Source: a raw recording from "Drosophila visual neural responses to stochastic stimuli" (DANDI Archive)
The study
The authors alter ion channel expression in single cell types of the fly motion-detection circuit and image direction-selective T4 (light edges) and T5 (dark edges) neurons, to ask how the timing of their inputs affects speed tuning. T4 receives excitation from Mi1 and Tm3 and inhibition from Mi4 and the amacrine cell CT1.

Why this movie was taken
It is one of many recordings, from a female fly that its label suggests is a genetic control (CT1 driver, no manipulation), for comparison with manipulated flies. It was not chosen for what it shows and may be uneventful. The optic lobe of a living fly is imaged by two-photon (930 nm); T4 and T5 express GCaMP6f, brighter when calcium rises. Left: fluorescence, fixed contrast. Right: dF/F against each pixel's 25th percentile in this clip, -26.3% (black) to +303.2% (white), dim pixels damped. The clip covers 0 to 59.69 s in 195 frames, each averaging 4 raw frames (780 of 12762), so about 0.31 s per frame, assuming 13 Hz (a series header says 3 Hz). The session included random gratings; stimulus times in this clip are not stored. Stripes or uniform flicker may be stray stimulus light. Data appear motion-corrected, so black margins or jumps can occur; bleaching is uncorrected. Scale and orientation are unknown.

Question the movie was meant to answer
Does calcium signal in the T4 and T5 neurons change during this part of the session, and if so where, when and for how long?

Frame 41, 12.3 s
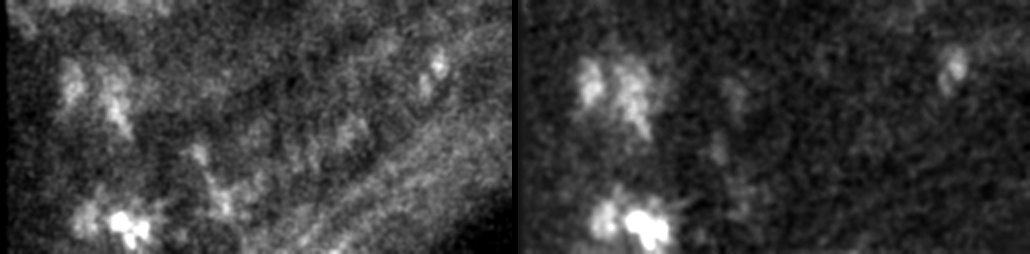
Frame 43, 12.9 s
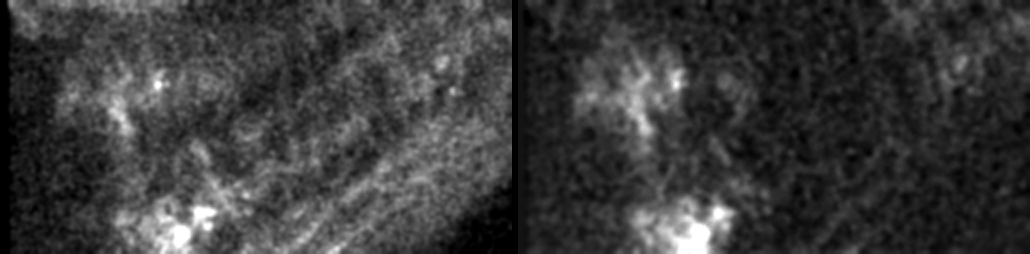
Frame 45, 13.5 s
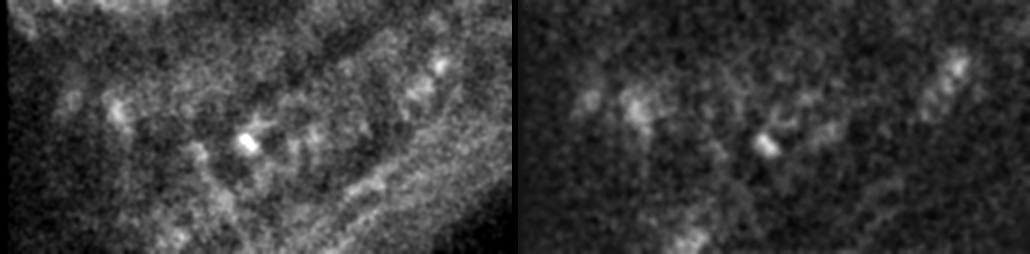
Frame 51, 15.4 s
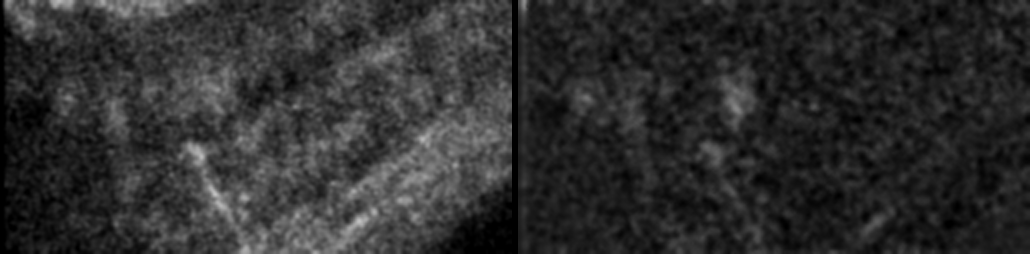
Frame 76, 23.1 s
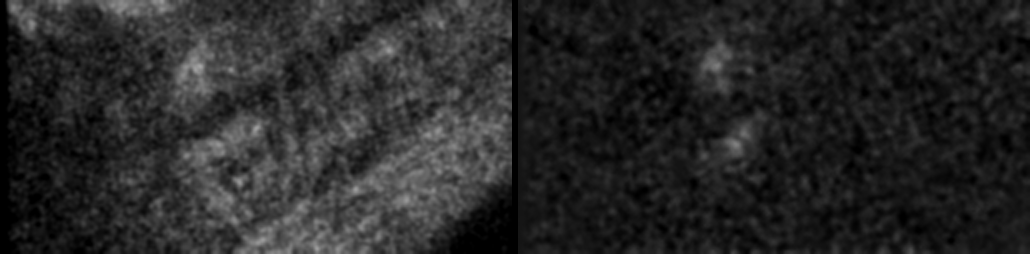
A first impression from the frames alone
Opposite sweep directions use neighbouring strips below the gap but overlap above it. Frames: arbors that light in inward order (about 12 and 24 s) and in outward order (about 34 and 46 s) lie in adjacent strips below the gap. Above the gap, the same places take part in both directions. Known: T4/T5 terminals in one lobula plate layer share nearly one preferred direction. Inference: the strips below are probably two oppositely tuned layers. The overlap above is harder to explain. It could be a different neuropil, layers cut obliquely, dendrites of mixed types, or layers tuned to the orthogonal axis responding weakly to both directions. Orientation is unknown.

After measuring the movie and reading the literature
Opposite motions light neighbouring layers of motion detectors
In the living fly brain, two opposite sweeps of activity, probably driven by edges moving in opposite directions, light two neighbouring strips of motion-detecting nerve endings in six of six flies, as the known layering predicts; sharing of the same places by both directions across a dark gap was found in only some flies and sweeps.

T4 and T5 cells detect moving edges and send their terminals to four layers of the fly's lobula plate, each preferring one cardinal direction, with adjacent layers representing opposite directions (PMC7069908). The first reader saw activity sweep inward twice and outward twice, in adjacent strips below a dark gap but in shared places above it. Stimulus direction, contrast polarity and layer markers are missing, so tissue identity and cause cannot be tested here.

The strips are real. In six of six movies the same four sweeps occur in the same order at nearly the same times, so a common stimulus probably opens each session (inference). The inward response lies lower in 43 of 45 image columns for one opposite pair and 39 of 39 for the other; same-direction pairs give 21 of 42 and 14 of 40 (summed). In this movie, repeats of one direction share 0.71 and 0.60 of their strongest pixels, opposite directions 0.03 to 0.20. At a looser threshold opposite directions share up to 0.58, and on the right one spot responds in three sweeps. Image shifts of at most 1.6 pixels cannot make offsets of 16-19, and averaging or smoothing could not make bands that alternate with direction. These are probably layers 1 and 2.

The overlap above the gap needs narrowing. Three patches respond alike to the first inward and first outward sweep, in reversed order, yet weakly or not at all to the other two. Sharing is therefore essentially one sweep pair. Fine alignment is barely better than in sideways-shifted maps (0.53 against up to 0.51). Elsewhere the overlap appears in two of five other flies, and the full pairing in only one of them.

That tissue may be layers 3 and 4, tuned to vertical motion. It is more active than the strips outside the sweeps: duration-matched, 24% of its active pixels are stronger then, against 3% below the gap. My first comparison (48% against 12%) was not duration-matched and overstated this. Against the reading, the sweeps still drive this tissue about three times as often as other times do. Dendrites in another neuropil, an oblique cut, oblique motion and polarity-specific terminals remain possible; a single optical plane could itself mix layers.

The source paper could not be opened, so whether it plots this is unknown. The layered direction map is already in print, and nothing about the strips is new. The shared patches are a single-trial lead, seen with this pairing in two of six flies, with ordinary explanations available. Interest is low.

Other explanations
1. In-plane displacement makes the strip offset. Against: shifts of 1.6 px or less against 16-19 px; repeat sweeps return to the same strip. A focus change would have to follow direction in six flies. Below 0.02.
2. Other neuropil or dendrites above the gap, responding by contrast polarity whatever the direction. For: A pairs with C, not B, in 2 of 6 movies. Against: absent in 4 of 6; neurites seem to cross the gap into the strips (by eye). About 0.2.
3. Vertical layers with T4 and T5 terminals, A/C being one polarity and B/D the other. A version of the main reading; polarity cannot be tested here. Roughly even odds given the main reading.
4. Oblique cut or blur mixing layers. Explains shared pixels, and perhaps the mixed spot at (122,71), but not why B and D fail above the gap. About 0.15.
5. Chance match from regularly spaced patches. For: the shift null nearly equals the observed value. Against: the three patches each peak in both A and C, in reversed order. This limits pixel-level claims, not the presence of both responses.
6. Diagonal or oblique sweeps. Sweep angle is unknown; PMC5047565 reports that diagonal motion activates regions shared with two cardinal directions. Not excluded.

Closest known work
NEAREST: PMC7069908 (opened, passages read), a review: T4/T5 encode a different cardinal direction in each of four lobula plate layers (citing Maisak 2013, Buchner 1984), adjacent layers represent opposite directions, T4 responds to ON and T5 to OFF edges. Same: adjacent opposite strips. Nothing about the strips is left as new; the A/C sharing above the gap is not described in the passages read.
PMC8769539 (opened, passages read): GCaMP6f in T4/T5 terminals, ON and OFF edges, layers A-D; A and B often diagonally tuned, C and D up/down. Differs: known directions, single-terminal ROIs.
PMC5047565 (opened, passages read): cardinal gratings activate specific sublayers; diagonal motion activates regions overlapping two cardinal regions. Closest to a shared-region result, but for diagonal motion.
PMC13211874 (opened, passages read): layer-resolved T4/T5 selectivity; blocking C2/C3 raises null-direction responses.
PMC5582866 (abstract only): four subtypes tuned to four cardinal directions.

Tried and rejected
A straight gap line misassigned part of the left outward strip to 'above'; replaced with a hand-drawn curved one, which moving by 8 px does not upset. The unmatched 'stronger outside the sweeps' figures (48% and 12%) were replaced by duration-matched ones (24% and 3%), which weakened the vertical-layer reading. Generality of the A/C pairing was tested and failed in most movies. In that test the outward strip was traced automatically, which is unreliable where it is curved or faint. Whole-field rank correlations were dropped: dim background dominates. Sweep windows for the other movies came from their kymographs.
Processing: 4-frame averaging blurs timing within 0.31 s and 1 px smoothing blurs edges; neither can create two bands that alternate with direction over 16-19 px. A single optical plane can mix depths and could produce shared pixels. The clip excerpt leaves one trial per sweep.
Could not be run: stimulus alignment, polarity, vertical motion, layer markers.

